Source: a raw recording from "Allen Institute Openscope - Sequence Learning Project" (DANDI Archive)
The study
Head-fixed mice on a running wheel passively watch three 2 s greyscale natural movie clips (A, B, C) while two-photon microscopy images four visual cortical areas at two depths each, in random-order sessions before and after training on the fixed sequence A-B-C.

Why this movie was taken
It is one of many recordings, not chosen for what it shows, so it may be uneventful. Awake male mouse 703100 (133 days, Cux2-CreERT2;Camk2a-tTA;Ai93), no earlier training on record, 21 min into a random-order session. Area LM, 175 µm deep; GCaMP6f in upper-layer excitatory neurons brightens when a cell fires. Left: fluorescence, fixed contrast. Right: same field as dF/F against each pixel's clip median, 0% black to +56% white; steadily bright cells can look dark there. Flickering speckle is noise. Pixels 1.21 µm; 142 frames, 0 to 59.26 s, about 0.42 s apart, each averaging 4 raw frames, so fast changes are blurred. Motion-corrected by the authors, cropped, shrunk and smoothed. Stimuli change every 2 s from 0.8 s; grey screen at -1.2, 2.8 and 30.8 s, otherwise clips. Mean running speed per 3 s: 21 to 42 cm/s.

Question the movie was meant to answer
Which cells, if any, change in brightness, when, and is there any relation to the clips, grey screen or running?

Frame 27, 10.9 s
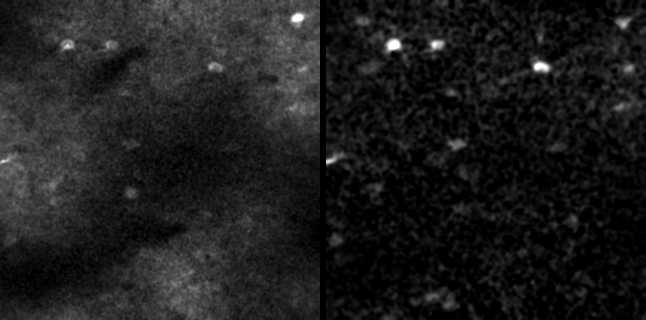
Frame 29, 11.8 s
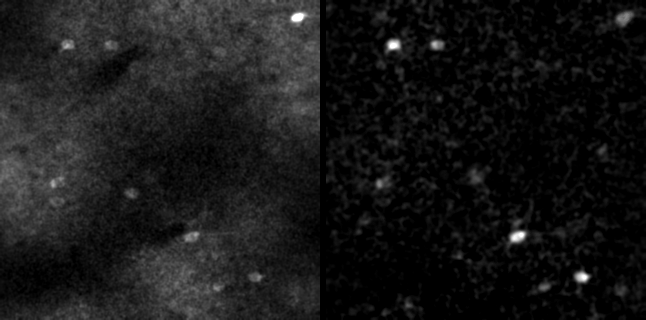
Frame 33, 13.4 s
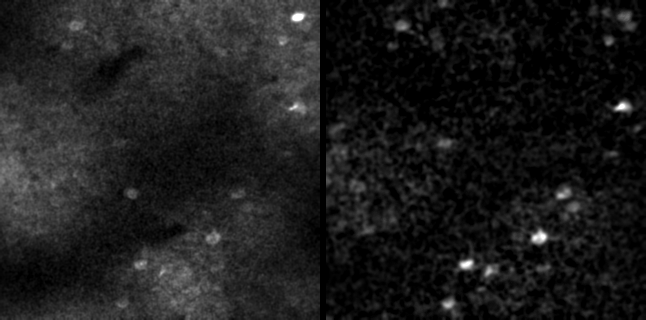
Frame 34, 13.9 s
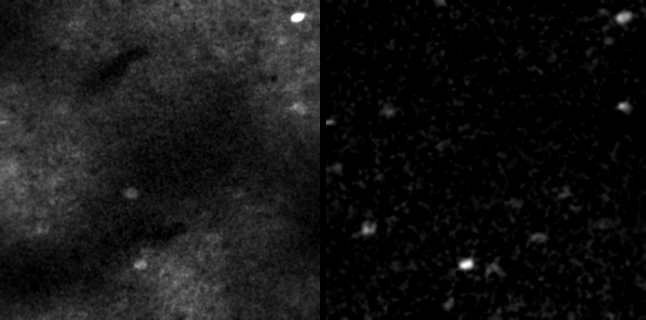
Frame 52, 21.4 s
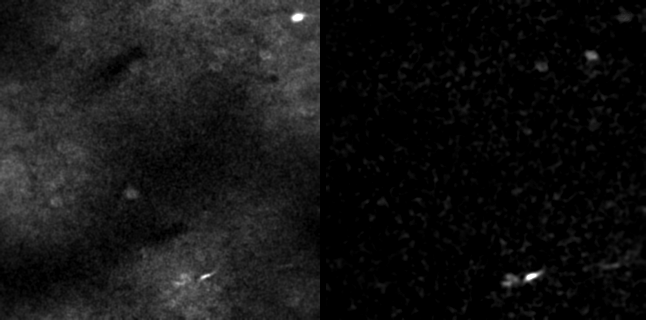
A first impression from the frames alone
A neuron reports the end of clip B whatever comes next. The notes list this soma at 10.9, 21.0, 22.7 and 30.7 s. The contact sheet adds 26.9 and 37.0 s at what looks like the same position. Each event falls about 1.9 to 2.2 s after a B began, and the next stimulus was A, B, B, grey, A and C in turn. A response to one particular next clip is therefore excluded. It fired after the 18.8 s showing although most of the field was quiet then. It could be a delayed response to B's last images, an OFF response to B's disappearance, or accumulated evidence about B. Some B endings seem to lack the event, so gain also varies.

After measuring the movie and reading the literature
A neuron fires near the end of one clip
In one minute of recording, a single nerve cell in a mouse's visual area LM lit up around the end of one film clip in 8 of its 10 showings and at 0 of 19 endings of anything else; whether it reacts to the clip's last pictures or to the clip stopping is leaning to the former but untested.

First, what could not be done. The tests that would settle the cause (B cut short, frozen or given another ending; all B endings of the session at the raw 9.5 Hz; gaze) are not available. The same cell two days later did not follow B (0 of 7), but none of nine other clip-locked cells kept its lock either, so that comparison is uninformative.

What is seen is solid for one cell in one minute. A compact soma, fixed in place except for a displaced weak frame 84, brightened around 8 of 10 endings of clip B and 0 of 19 endings of A, C or grey. The hits were followed by A, B, grey and C, so no particular next stimulus explains them. Allowing for the cell having been picked from 115 candidates, three clips and many lags, shuffled labels matched it in 1 of 5,000 runs. Running did not explain response size.

Could the processing have made it? The trace comes from the fluorescence panel, not the dF/F display. Averaging four raw frames blurs timing but cannot make a cell prefer B. The excerpt matters more: ten B showings out of a long session, so the fall in size from z=19 to under 3 may be local to this minute. That fall was noticed afterwards, in 1 of 7 reliable cells; its cause is untested.

Why does it fire then? I favour B's last images over B's disappearance, at about 0.65 to 0.22. In eight fit settings the cell comes less than 2 s after each of six early-onset cells, whereas an offset response of matching latency would come 2 s after. Against this: one other fit leaves a lead of only 0.05 s, within the rounding of the onset times; single trials scatter, with the largest event the latest; if stamps mark frame starts, the absolute time fits an offset response. An end-expectation signal also remains possible.

The surroundings favour the ordinary account: 11 of 115 ROIs in this field are clip-locked, at different moments of the clips. Cells as late as this one are few elsewhere, 1 of 34 reliable cells by the strict criterion, more by a looser one.

Nearest opened paper: PMC8397750, where V1 cells give brief movie-locked episodes with stable timing and variable gain; PMC8397766 and PMC10619982 report drifting peaks and movie-fields. What remains new is only this instance: an LM cell at one clip's end, independent of what follows, fading within a minute.

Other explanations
1) Offset response to B's disappearance or the change of image (about 0.22, raised). For: the event straddles the offset; next stimulus irrelevant; points b-d above. Against: 0 of 19 other endings, so it must depend on B's last frame; gap to onset cells under 2 s in all 8 settings. Not excluded. 2) Elapsed-time, accumulated-evidence or end-expectation signal for B (about 0.08). Consistent with the locking; B was probably shown many times earlier (inference). No ramp is seen before events, but a brief signal would not need one. Untested. 3) Response to one particular next stimulus: excluded, hits precede A, B, grey and C. 4) Running or arousal: rho -0.12 with 3 s speed; pupil and gaze unavailable. 5) Artefact or chance (under 0.03): fixed compact soma, field-wide p about 0.0002, neighbour silent at the 8 hits. Cause of the falling response is unknown: bleaching is unlikely (two other B-locked cells steady); gaze drift, adaptation, slow fluctuation or a small depth shift are all open and untested.

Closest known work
Nearest opened: PMC8397750 (Xia 2021; passages): mouse V1 layer 2/3 cells answer a repeated natural movie with brief spiking episodes (median 0.66 s), stable in time but variable in gain. Same: brief, fixed-time, gain-varying response in excitatory upper-layer cells. Differs: V1, one 30 s movie after grey, gain change over weeks; here LM, 2 s clips in random order, a fall within a minute. PMC8397766 (Marks 2021; opened, passages): single response peaks to a movie appear and vanish across sessions in V1; slower scale. PMC10619982 (Purandare and Mehta 2023; opened, passages): movie-fields in 97% of LGN, V1 and AM-PM cells; the retrieved passages did not cover LM or clip endings. PMC12094227 and PMC2441438 (abstracts only): omission and offset responses to other stimuli. Left as new: only the instance, one LM cell at one clip's end independent of the next stimulus, with a within-minute fall (1 cell).

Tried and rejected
Response to a following clip (rejected). Running as cause of the varying size (rejected). Neighbour contamination at the two missed endings (ring moved away; both still below z=3). Bleaching or xy drift for the fall (not supported). Selection of an eye-catching cell (field-wide maximum shuffle, 1 of 5,000). Following the cell to day+2: fields register (local correlation 0.88) but 0 of 10 clip-locked cells kept their lock; depth mismatch, training, turnover or lower sensitivity are possible. Absolute latency is not resolvable, since the record does not say whether stamps mark frame start or centre. Dating visual onset from population event counts gave no clear peak. Earlier draft figure of a 0.15-0.4 s lead over onset cells: withdrawn, since other fits allow as little as 0.05 s.

